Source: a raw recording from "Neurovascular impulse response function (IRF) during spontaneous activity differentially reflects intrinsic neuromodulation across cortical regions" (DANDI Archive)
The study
The authors image the dorsal cortex of awake, head-fixed mice through a wide-field microscope and ask whether the coupling between neuronal activity and blood vessels depends on neuromodulation and arousal, and how it differs across cortical regions.

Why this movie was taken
It is one of many resting-state recordings, not chosen for its content, so it may be uneventful. Female Thy1-jRGECO1a mouse Thy1_302, no stimulus. One hemisphere, front up, midline at left; the picture may be rotated or mirrored. Four simultaneous panels of the same field, brighter meaning more, left to right: neuronal calcium (jRGECO1a); norepinephrine (GRAB-NE sensor); change in total hemoglobin (blood volume); change in deoxyhemoglobin. The 56.1 s excerpt has 188 frames, about 0.3 s apart, each averaging three originals, lightly smoothed, with fixed contrast per panel. Single cells are not resolved; no scale; black is outside the brain mask. No motion or bleaching correction was added. Vessel outlines or dimming in panels 1-2 can be artefacts. Pupil and whisking were recorded: whisking is highest at about 7-11 s, the pupil widest at about 38-43 s.

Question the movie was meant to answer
How do calcium, norepinephrine, blood volume and deoxyhemoglobin change over time and across the cortex during spontaneous activity, and how do they relate to each other and to arousal?

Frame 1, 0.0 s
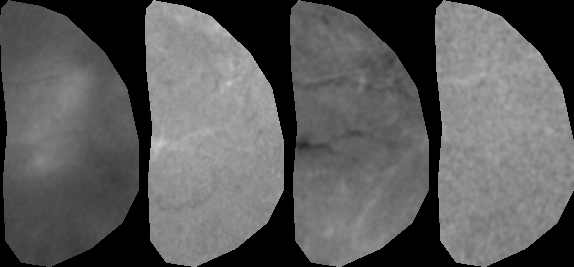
Neurons, noradrenergic axons and blood vessels share this dorsal cortex. Thy1-driven jRGECO1a reports calcium mainly in excitatory pyramidal cells, pooled over many cell bodies and neurites. GRAB-NE reports extracellular norepinephrine, released by widely branching locus coeruleus axons whose firing rises with arousal. From other work, local activity dilates arterioles within about a second or two, raising total hemoglobin, and the inflow of oxygenated blood usually washes out deoxyhemoglobin; norepinephrine can oppose this by constricting vessels. The recording asks how these influences combine, region by region, without a stimulus.

At the start, the cortex is modestly and unevenly active: calcium is raised in an oblique band running from a fronto-lateral patch to a second focus nearer the midline, probably within somatomotor cortex, while posterior cortex is quieter. Norepinephrine is fairly even across the hemisphere, as expected of a diffuse projection. Blood volume is lower in the front half, most clearly along branching surface vessels reaching from the midline, which suggests that these vessels are relatively narrowed, perhaps by earlier activity or arousal. Some of the same vessels look bright in the GRAB-NE panel, probably because less hemoglobin absorbs less light, rather than from local release. Deoxyhemoglobin is nearly uniform, so no region shows a marked oxygenation change yet.

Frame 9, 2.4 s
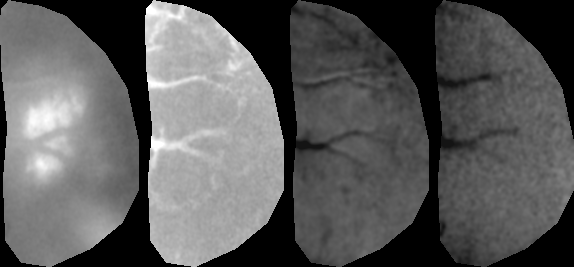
A burst of pyramidal-cell firing has just ignited in medial, probably somatomotor, cortex. After about two seconds of weak, shifting activity, calcium jumps between 2.1 and 2.4 s, with a smaller posterolateral rise. Such synchrony suggests a coordinated network event, perhaps linked to movement. A branching vessel shadows the tissue, so the separate-looking foci may be partly one active territory.

Norepinephrine signal also rises between vessels across the hemisphere in the same step. A diffuse locus coeruleus pulse is possible, but falling hemoglobin, which absorbs less light, is large enough to explain much of it.

Blood volume rises gently until about 1.8 s, then drops, steepest in frontal cortex and within the same 0.3 s as the calcium jump, emptying vessels that run to the midline. That is too fast for arterioles to have answered this burst. Pressure-driven emptying of surface veins during a movement is plausible, and paired bright and dark edges on the frontal vein hint that the brain shifted. Deoxyhemoglobin was already falling before the burst and is low by 2.1 s, most strongly in the same vessels, which are probably veins draining better-oxygenated blood. Their low hemoglobin is therefore weak evidence for active narrowing. Any dilation driven by the new burst has yet to appear.

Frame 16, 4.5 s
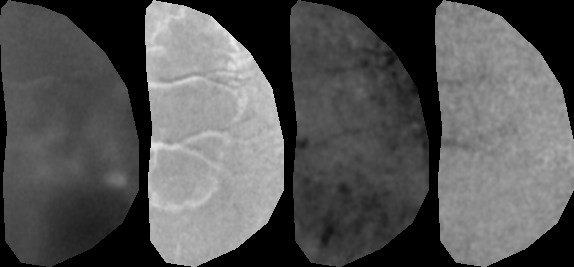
The medial burst has ended, and the vessels have given a brief response that fits neurovascular coupling. Pyramidal-cell calcium fades by about 3.6 s. Blood volume climbs from 2.7 s, is highest near 3.6 s over a territory wider than the burst, and falls below its 2.4 s level by 4.5 s. Arteriolar dilation probably spread beyond the active cells. Midline-draining veins lose deoxyhemoglobin at 3.6-3.9 s, then recover, as expected if oxygenated inflow transiently outpaced consumption.

Neurons then quieten widely, perhaps through synchronized withdrawal of excitation; blood absorption alone cannot explain this, since hemoglobin is falling too. Small lateral foci still fire, the latest beside a strongly silenced posterior territory, possibly visual cortex.

GRAB-NE signal dips as blood volume peaks and rises as it falls, with looping vessels switching from dark to bright. Hemoglobin absorption probably contributes substantially, weakening my earlier noradrenergic pulse, although norepinephrine-driven constriction could also contribute to the late fall in blood volume.

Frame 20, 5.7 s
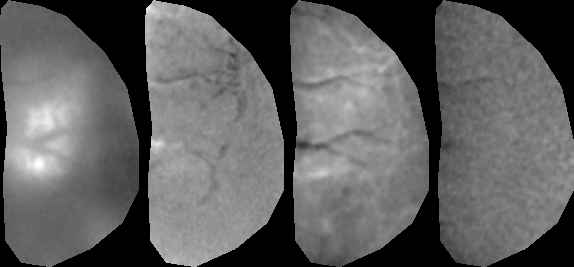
Medial pyramidal cells fire together again, in the same territory as the 2.4 s burst. Calcium rises at 4.8 s, strengthens by 5.1 s and is still high at 5.7 s, while the silenced posterior cortex partly recovers. Recurrence about 2.4 s later suggests a rhythmic network state, or repeated movement.

Blood volume bottoms out at 4.8 s, then climbs across the hemisphere, with an early bright strip beside the posterior active focus. Neurovascular dilation probably contributes, but such a fast, widespread rise could also be part of an ongoing vascular oscillation. Deoxyhemoglobin rises broadly until about 5.1 s, more consistent with reduced inflow than with local oxygen use, then falls as fresh blood arrives. Midline-draining veins lag: they still carry relatively deoxygenated blood at 5.4 s and remain low in hemoglobin at 5.7 s.

The looping vessels flip from bright to dark in GRAB-NE as blood returns, again favouring absorption; no separate norepinephrine pulse is evident.

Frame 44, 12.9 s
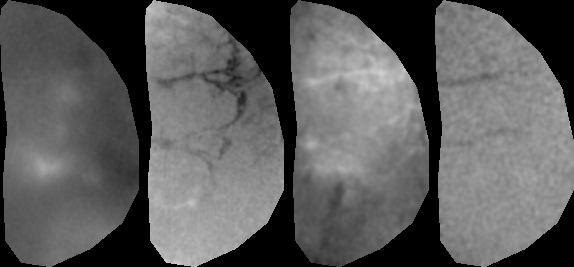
Cortical activity shifts from the medial territory to lateral cortex as whisking peaks, and the blood supply follows. The medial pyramidal cells intensify to about 6.6 s and have largely fallen quiet by 8.1 s. Activity moves to the anterolateral border, where it peaks at 7.5 s, with a short-lived posterior and posterolateral burst just before, probably including face or whisker-related cortex. Frontolateral cells fire again at about 11.4 s.

Medial blood volume, strongest in a posterior-medial strip, peaks at 7.2-7.5 s, under a second after the medial cells. Branching vessels entering from the lateral side, probably middle cerebral artery branches, brighten strongly in hemoglobin at 6.9-8.1 s. A posterior branch and the anterolateral tissue follow, peaking near 9.6 s, about two seconds after local calcium; the weaker second burst is followed by a smaller local rise at 12.0 s. This strengthens the case for activity-driven dilation, with upstream arteries recruited too. Deoxyhemoglobin is lowest at 6.3-6.9 s, most in midline-draining veins, indicating inflow beyond oxygen demand.

By 12.9 s anterolateral firing has faded and a small medial focus has reignited, while blood volume declines more slowly and deoxyhemoglobin recovers. GRAB-NE darkens along the swollen vessels, so absorption dominates there. Its modest posterior rise by 8.1 s accompanies a local fall in blood volume, so it is weak evidence for arousal-related norepinephrine.

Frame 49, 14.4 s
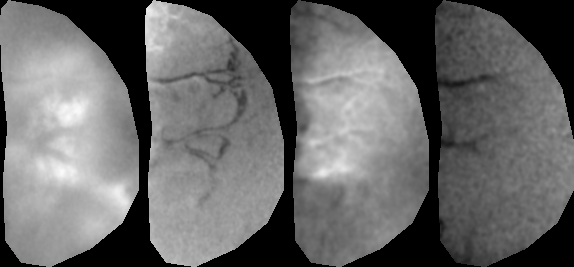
Pyramidal cells move from local medial activity to firing across almost the whole hemisphere. The posterior-medial focus fades at 13.2 s, paired medial foci appear by 13.5 s, and calcium then jumps widely at 14.1 s, strengthening at 14.4 s with a new posterolateral focus. Such rapid recruitment suggests a brain-state change or movement, though whisking peaked earlier. Vessels crossing the medial territory probably make its active patches look more divided than they are.

Blood volume rises by 13.5-13.8 s, before the broad surge, most in a posterior-medial strip near the 12.9 s focus. That earlier firing may have dilated local arterioles, but the wider rise suggests an ongoing vascular oscillation or a shared arousal drive. Deoxyhemoglobin is already falling from 13.2 s, so inflow too began before the surge; midline veins carry more hemoglobin yet less deoxyhemoglobin, so oxygenated inflow exceeds demand.

GRAB-NE brightens anteromedially, where hemoglobin falls. Absorption could explain this, although local norepinephrine and constriction remain possible; no hemisphere-wide release is evident.

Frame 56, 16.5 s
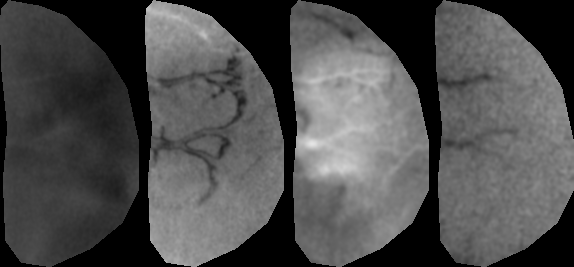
The hemisphere-wide burst collapses and the vessels answer it. Pyramidal-cell calcium falls steeply from 14.4 to 15.0 s, then sinks into widespread quiet, deepest laterally. This low outlasts the hemoglobin peak, so absorption alone cannot explain it; synchronized loss of excitation, a cortical down state, is plausible.

Blood volume keeps climbing to 15.0-15.6 s, about a second after the calcium jump. Branching arteries entering laterally fill strongly, then fade by 16.5 s, while vessels near the midline stay full, as expected if drainage lags arterial dilation. The rise began before the broad burst, so neurovascular coupling probably amplified an ongoing swing.

Deoxyhemoglobin rises partway back at 14.7-15.0 s, still more than 1 µM below zero change, although blood volume is rising: increased oxygen use is possible, but so is the end of the earlier washout. Tissue and midline veins drop again by 15.3-15.6 s, indicating renewed oxygenated inflow.

GRAB-NE darkens along filled vessels, and a frontal vessel brightens as it loses hemoglobin. Absorption explains both, leaving no clear norepinephrine pulse.

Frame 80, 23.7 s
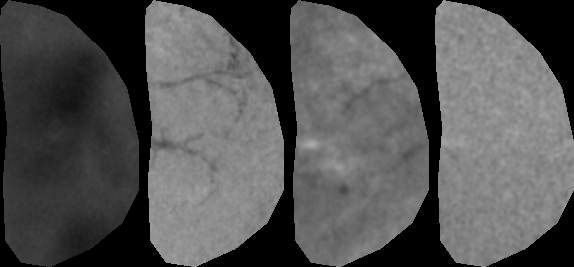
A burst of pyramidal-cell firing visits posterior cortex, probably visual areas, and the blood supply answers within about a second. A small, intense posterolateral focus flashes at 17.4 s. Firing then spreads along the posterior edge from 18.0 s, is strongest at 18.9 s with medial recruitment, and is mainly medial and weak by 20.1 s. Calcium is deeply reduced anterolaterally and at the posterior edge by 23.7 s.

Blood volume climbs from 18.9 s to a peak at 19.2-19.5 s, largest in posterior and posterior-medial cortex and weakest in frontal cortex, about 0.6 s after the posterior calcium peak; deoxyhemoglobin is lowest at 19.5-19.8 s. That place and delay fit neurovascular coupling. It has ebbed by 20.1 s. A smaller refill at about 21.3 s and a trough at 22.5 s follow while neurons stay mostly quiet; weak calcium changes may contribute, or the vessels may be oscillating on their own. Midline veins carry more deoxyhemoglobin at 17.7 s, consistent with reduced inflow before the burst.

Lateral arterial branches, filled at 16.5 s, fall below their surroundings by 22.5-23.7 s, suggesting narrowing as drive wanes. Frontal GRAB-NE vessels brighten as hemoglobin falls, so absorption still obscures any noradrenergic contribution.

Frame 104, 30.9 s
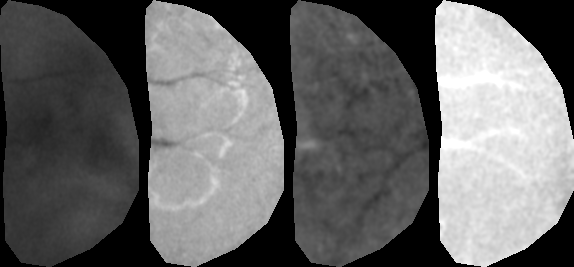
Cortical neurons join in another broad burst, then fall quiet as the blood supply ebbs. Pyramidal-cell calcium rises at 25.2 s, peaks at 25.5 s across the hemisphere and most at the posterior edge, probably visual cortex, and is nearly gone by 26.4 s. As it peaks, frontal vessels and midline veins lose hemoglobin and frontal GRAB-NE brightens; paired vessel edges suggest a brief movement.

Blood volume, low at 24.3-24.6 s, is highest at 26.1 s across all but frontal cortex, about 0.6 s after the burst, as neurovascular coupling predicts. It is low again at 27.3-27.6 s. A second rise peaks at 28.5 s, before the next, weaker medial and posterior firing at 29.1-29.4 s, and that firing brings no general refill. Coupling is therefore uneven, and an ongoing vascular oscillation probably contributes.

Deoxyhemoglobin mostly mirrors blood volume, peaking at 24.6, 27.6 and, highest of all so far, 30.9 s in tissue and midline-draining veins, while a lateral arterial branch is low in hemoglobin. Apart from a small posterolateral focus at 30.3 s, neurons are quiet and medial cells deeply so. Reduced inflow, leaving blood longer to give up oxygen, explains this better than extra consumption.

GRAB-NE brightens diffusely at 30.6-30.9 s. Norepinephrine-driven constriction is possible, but loops switching from dark to bright still point to hemoglobin absorption.

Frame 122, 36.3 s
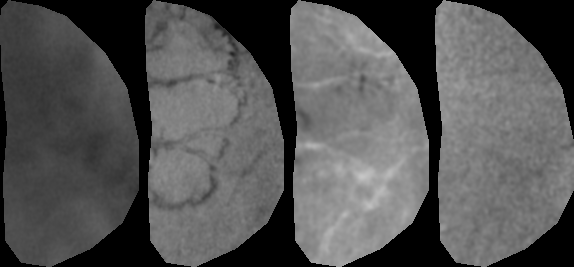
Posterior pyramidal cells drive much of this interval, and the blood supply ends it with a large inflow. A brief posterolateral focus fires at 31.8 s, and medial cells are deeply quiet by 32.7 s. A broader posterior band, probably including visual cortex, fires at 34.5 s, concentrates into a bright posterolateral focus at 34.8-35.1 s, joined by a frontolateral focus at 35.1 s, and has mostly faded by 35.4 s.

Blood volume answers these events unequally. After the small focus it falls, with no obvious local rise, and frontal vessels lose hemoglobin by 33.6 s. After the larger burst it rises first in posterior and posterolateral tissue at 35.4 s, then widely by 36.3 s, filling lateral arterial branches and vessels near the midline. Posterolateral blood volume peaks at 35.7-36.3 s, about a second after local calcium. That place and delay fit neurovascular coupling; the spread beyond active cortex suggests upstream dilation or another vascular swing.

Deoxyhemoglobin is still high in tissue and midline veins at 35.4 s, then drops everywhere by 36.3 s, so washout lags the first filling.

GRAB-NE darkens along the refilled loops. Absorption explains this, and no norepinephrine rise is yet evident before the pupil's widest period.

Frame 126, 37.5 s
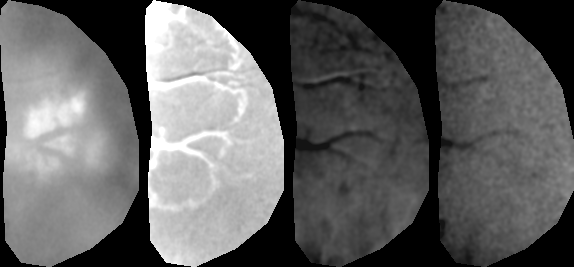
The cortex appears to enter a sudden arousal or movement event. Pyramidal-cell calcium rises weakly by 36.9 s, forms medial and more lateral foci at 37.2 s, then surges in probable somatomotor cortex at 37.5 s, with a forked vessel shadowing part of the territory.

GRAB-NE jumps from 37.2 s, strongly even between vessels, making this the best candidate yet for a locus coeruleus pulse, just before the widest pupil. Bright vessel loops show that lost hemoglobin absorption contributes too, perhaps substantially.

Blood volume is already falling at 36.9 s and drops across the hemisphere by 37.5 s, emptying midline-draining veins. That is early and fast for constriction by the new norepinephrine; pressure-driven venous emptying during movement is plausible, especially since paired bright and dark vessel edges suggest the brain shifted. Deoxyhemoglobin falls to 37.2 s, then partly recovers in tissue while those veins stay low, so less blood, not just better oxygenation, explains the drop. Any dilation driven by the medial burst is not yet visible.

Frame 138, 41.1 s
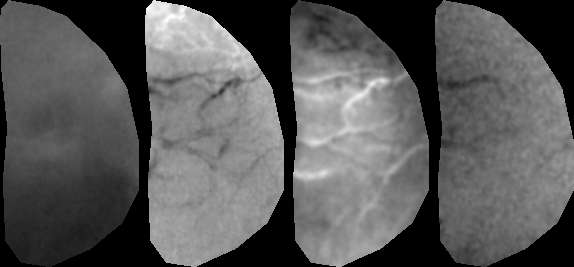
The cortex sustains a strong, probably movement-related burst under raised norepinephrine, and its arteries answer with a large inflow. Medial pyramidal-cell calcium dips at 38.1 s as posterior, probably visual, cortex ignites. Both territories are strong at 38.7 s and peak near 39.0 s. Firing then collapses into quiet by 41.1 s, deepest posteriorly. Paired bright and dark vessel edges are strongest at 38.4-39.9 s and fade as activity ends, suggesting the brain stayed displaced, as in sustained movement.

Blood volume rises from 38.1 s. Lateral arterial branches and posterior tissue fill most by 39.9-40.5 s, about a second after peak calcium, which fits neurovascular coupling. Deoxyhemoglobin stays near its low from 38.4 to 40.2 s, so inflow exceeds demand, then recovers while the arteries remain full.

GRAB-NE falls back from its 37.5 s jump as blood returns, but far less than the filling should darken it. Judged by how it followed hemoglobin earlier, the signal between vessels stays about 1-1.5% too bright in frontal, medial and posterior cortex alike, as the pupil widens. Calcium does not explain it fully: earlier bursts lacked so large an excess, and it outlasts the firing. A sustained, diffuse norepinephrine release is the likeliest reading, with brain motion a caveat. Frontal cortex barely gains blood; norepinephrine-driven constriction is possible, but weaker frontal firing could also explain it.

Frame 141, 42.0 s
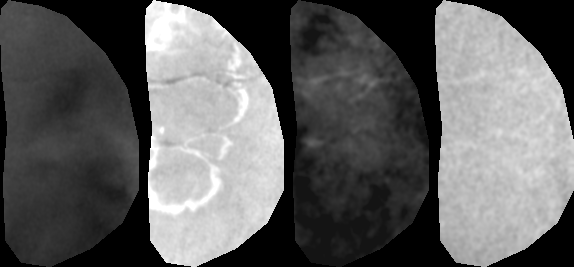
The cortex's blood supply swings rapidly from overfilled to depleted, while its neurons stay quiet. Blood volume falls from 41.4 s and collapses by 42.0 s, deepest posteriorly, as lateral arterial branches fade into the tissue. Deoxyhemoglobin climbs everywhere, and the frontal midline-draining vein switches from low to slightly above its surroundings. Less blood but more deoxyhemoglobin means a large loss of oxygenated blood, so reduced arterial inflow fits better than the venous emptying suggested at 37.5 s.

Pyramidal-cell calcium shows only a small frontolateral flicker at 41.4 s, then sinks further, so extra oxygen use is unlikely; rising deoxyhemoglobin may exaggerate this dimming. Arterioles probably constrict as neuronal drive ends, perhaps as a vascular rebound.

GRAB-NE rises between vessels too, with the pupil near its widest. Most of this step tracks hemoglobin loss, and emptied loops turn bright while a frontal vessel retaining hemoglobin stays dark, so absorption drives the step itself. Beneath it, the signal remains about 1% brighter than hemoglobin predicts although neurons are silent, so norepinephrine is probably still raised. It could be adding constriction to the loss of neuronal drive, though the movie does not separate the two.

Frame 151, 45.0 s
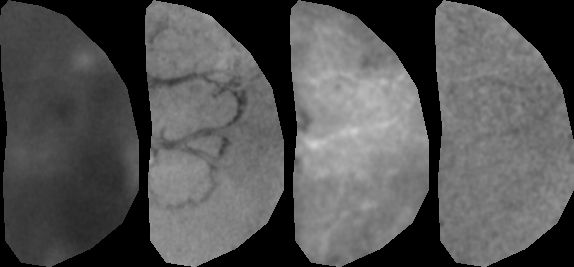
The cortex passes from vascular undersupply into renewed inflow, while neural activity moves from lateral to medial cortex. Blood volume begins recovering posteriorly by 42.6 s, yet deoxyhemoglobin peaks in tissue at 42.6-42.9 s as lateral arterial branches stand out as poor in hemoglobin. This strengthens the case for reduced arterial inflow at 42.0 s. Tissue then clears first, leaving deoxyhemoglobin in midline-draining veins at 43.5 s, as expected when oxygen-depleted blood moves downstream.

Pyramidal cells fire laterally by 42.6-42.9 s beside deeply quiet posterior cortex. Activity shifts to an oblique band by 43.5-44.1 s, broadens into an arc around medial cortex at 44.4 s, and collapses by 45.0 s. This could be a travelling wave or sequential recruitment during movement.

The strong refilling at 45.0 s, with a midline vein rich in hemoglobin but no longer in deoxyhemoglobin, follows soon enough for neurovascular coupling to contribute, though vascular rebound began earlier. GRAB-NE falls and its loops darken as blood returns, mostly by absorption. Its excess over what hemoglobin predicts, about 0.8%, nonetheless lasts to 44.4 s and is largely gone by 45.0 s, as the pupil narrows. Norepinephrine thus probably ebbs here, just as the cortex refills; relief of constriction is one possible link.

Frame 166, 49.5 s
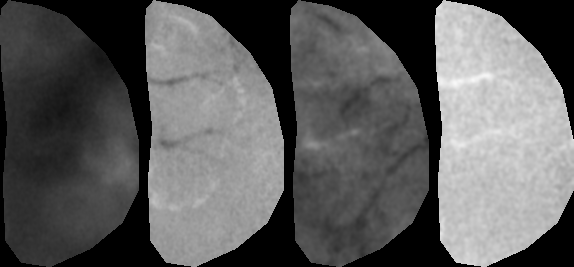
The blood supply swings twice between filling and depletion while pyramidal cells fire only in weak, scattered foci. At 45.6 s midline-draining veins still carry oxygen-rich blood from the last inflow: they are full but low in deoxyhemoglobin. Blood volume then falls by 46.5 s, deepest in frontal vessels, partly recovers by 48.0 s, and is low again at 49.5 s, when a long lateral arterial branch stands out as depleted. Small hemisphere-wide calcium changes, low at 46.2 s and higher at 47.4 s, precede the trough and refill by about half a second, so weak shared neuronal drive may contribute. The swings are large for so little activity, so rhythmic arteriolar tone remains likely.

Local coupling also persists. A frontolateral focus strengthens from 48.0 s to a peak at 48.9 s, and its tissue gains blood by 49.5 s while the rest of the hemisphere is depleted.

Deoxyhemoglobin follows the first trough, staying high to 47.4 s, clears by 48.6 s, then climbs steeply. By 49.5 s the midline veins hold abundant deoxygenated blood. Medial neurons are deeply quiet and only a posterolateral patch fires, so reduced arterial inflow explains this hemisphere-wide rise better than oxygen use.

GRAB-NE brightens most where frontal vessels empty at 46.5 s, while the still-filled veins stay dark. Absorption suffices, with the pupil back near its usual size.

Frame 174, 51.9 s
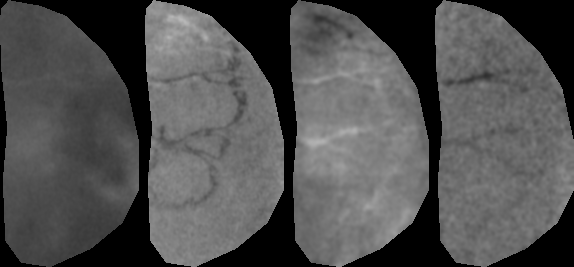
The cortex refills with oxygen-rich blood, except in anteromedial frontal cortex. Blood volume starts recovering by 49.8-50.4 s, mostly posteriorly, as the depleted lateral arterial branch blends back into the tissue. The posterolateral firing at 49.5 s may contribute, but the breadth of the refill favours another swing of arteriolar tone.

Deoxyhemoglobin stays high to 50.4 s and clears steeply between 51.0 and 51.6 s. The midline veins then turn low in deoxyhemoglobin while full of blood, the frontal one first, so inflow now exceeds demand.

Pyramidal-cell activity hops from a brief frontolateral focus at 50.4 s to a medial one at 51.0 s, which followed the start of refilling and so cannot have triggered it. The tissue of the frontolateral focus gains blood to a peak at 51.3 s, about 0.9 s after its cells fired and above the rest of the hemisphere, as neurovascular coupling predicts. The anteromedial frontal patch, which shared none of that firing, instead loses blood by 51.6-51.9 s. GRAB-NE brightens there: local norepinephrine-driven constriction is possible, but reduced absorption suffices, as the loops elsewhere darken with filling.

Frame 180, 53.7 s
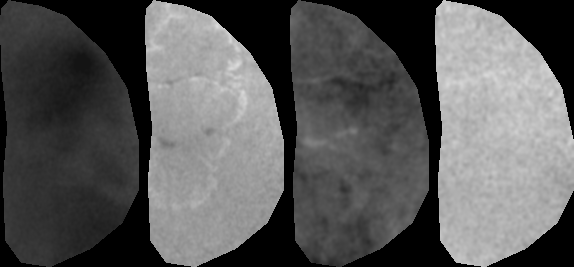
The cortex swings back into undersupply, but recently active tissue holds its blood longest. Pyramidal cells fire medially and then posteriorly at 52.2 s. A posterolateral remnant is gone by 52.8 s, and apart from a small lateral-edge focus at 53.1-53.4 s, neurons fall quiet, most deeply anterolaterally.

Blood volume ebbs from the front first. A medial patch around a midline-draining vein stays full from 52.5 to 53.1 s, about a second after the medial firing, which fits local neurovascular coupling. Posterolateral tissue also stays relatively full, but both patches lose blood by 53.7 s, so the wider swing in arteriolar tone probably overrides them.

The veins lose their oxygen-rich contrast by 52.8 s, and deoxyhemoglobin then jumps hemisphere-wide at 53.7 s. With neurons quiet and blood volume falling, reduced arterial inflow again explains this best.

GRAB-NE rises diffusely as emptied loops turn bright and vein segments still holding blood stay dark. Absorption probably dominates, though norepinephrine-driven constriction remains possible.

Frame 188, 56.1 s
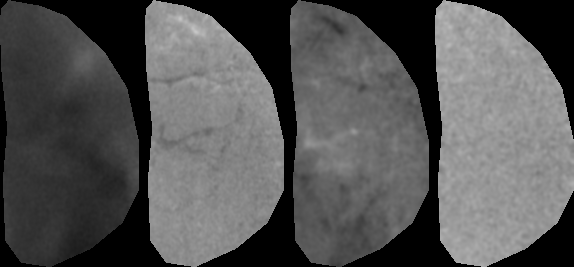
The cortex's blood supply recovers once more, with the strongest refilling near freshly active medial neurons. Pyramidal-cell activity moves from a lateral band at 54.0 s to a small posterolateral focus at 54.6 s, then a medial focus strongest at 54.9-55.2 s. By 56.1 s a frontolateral focus remains amid widespread quiet.

Deoxyhemoglobin climbs until 54.6 s, filling midline-draining veins, then falls steeply in tissue; the veins clear only by 55.8 s. Oxygen-rich inflow probably reaches tissue before the depleted blood drains. Blood volume rises from 54.6 s, peaks broadly near 55.2 s, and lingers around the medial focus at 56.1 s. Local neurovascular coupling fits that persistence, superimposed on another swing in arteriolar tone.

Frontal cortex refills late and incompletely, keeping a depleted vessel where GRAB-NE is bright. Norepinephrine-driven constriction is possible, but loops darkening with refilling favour absorption. The excerpt therefore shows local coupling within larger vascular swings, without isolating norepinephrine's role.

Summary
Pyramidal-cell activity raises calcium, and arterioles respond by bringing in oxygenated blood, which usually washes out deoxyhemoglobin. Norepinephrine may oppose this by constricting vessels.

Medial cells, probably somatomotor, fired repeatedly (2.4, 4.8-6.9 and 12.9 s), and activity moved laterally as whisking peaked near 7.5 s. Near-hemisphere-wide bursts came at 14.1-14.4 and 25.5 s, and posterior bursts, probably visual, at 18.9 and 34.5-35.1 s. A strong, probably movement-related burst spanned medial and posterior cortex at 37.5-39.3 s. Widespread quiet usually followed.

Blood volume rose roughly half a second to a second after the larger bursts (15.0-15.6, 19.5, 26.1, 36.3, 39.9-40.5 s), filling lateral arterial branches. It collapsed at 42.0 s after firing stopped, while deoxyhemoglobin climbed, then alternated between depletion and refilling until 56.1 s. Midline-draining veins often changed oxygenation after the tissue. GRAB-NE mostly mirrored hemoglobin: vessel loops darkened with filling and brightened with emptying, as absorption predicts. The exception was 37.5-44.4 s, around the widest pupil, when it stayed about 1% brighter than hemoglobin predicts throughout the hemisphere.

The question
The movie answers this partly. Calcium was fast and regionally patchy; blood volume was broader and followed hemisphere-wide calcium by about 0.6-0.9 s overall (correlation about 0.6). Deoxyhemoglobin moved opposite to blood volume, about 0.3 s behind. Coupling was uneven. Small active foci often filled about a second later (35.1-36.0, 50.4-51.3 s), even when the rest of the cortex was depleted (48.9-49.5 s). Anterolateral filling took about two seconds (7.5-9.6 s), some firing brought no general refill (29.1 s), and frontal cortex gained little blood during the strongest burst, when its own calcium was also lowest.

Norepinephrine probably rose diffusely with arousal: the hemoglobin-corrected excess began with the 37.5 s burst, outlasted the firing and ended by 45.0 s as the pupil narrowed. Brain motion and some shared variation with calcium are caveats; in other work, widefield GRAB-NE responses could be hard to tell from hemoglobin effects [PMC12119086]. Its vascular effect remains unresolved, since blood first rose and then collapsed while it was raised. Lateral activity and inflow accompanied whisking (6.9-9.6 s). One excerpt cannot establish how arousal alters coupling.

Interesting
First, blood volume and deoxyhemoglobin swung oppositely across the hemisphere while neurons were quiet or only locally active (46.5, 49.5, 53.7 s), refilling every 3-5 s. Even then, small hemisphere-wide calcium changes led blood volume by about 0.3-0.6 s, so weak shared neuronal drive may take part, but the swings were large for so little calcium. Arteriolar vasomotion, systemic pressure or breathing could add to them. I am fairly sure of the swings but unsure of the cause. Record blood pressure and respiration, image arteriole diameter, and silence cortex locally.

Second, blood collapsed at 42.0 s with norepinephrine probably still raised and neurons silent, and refilled by 45.0 s as norepinephrine ebbed. This could be constriction by norepinephrine, simple loss of neuronal drive, or vascular rebound. Confidence is low with one event. Block adrenergic receptors locally, and use an inactive green fluorophore as a control for absorption and motion.

Third, activity passed from lateral to medial cortex at 42.6-44.4 and again at 54.0-55.2 s, but from medial to lateral at 6.6-7.5 s. This could be travelling waves or movement-related recruitment along connected areas. Confidence is low with so few events. Compute hemoglobin-corrected calcium lag maps over many recordings, align them to facial and body video, and silence the starting area.

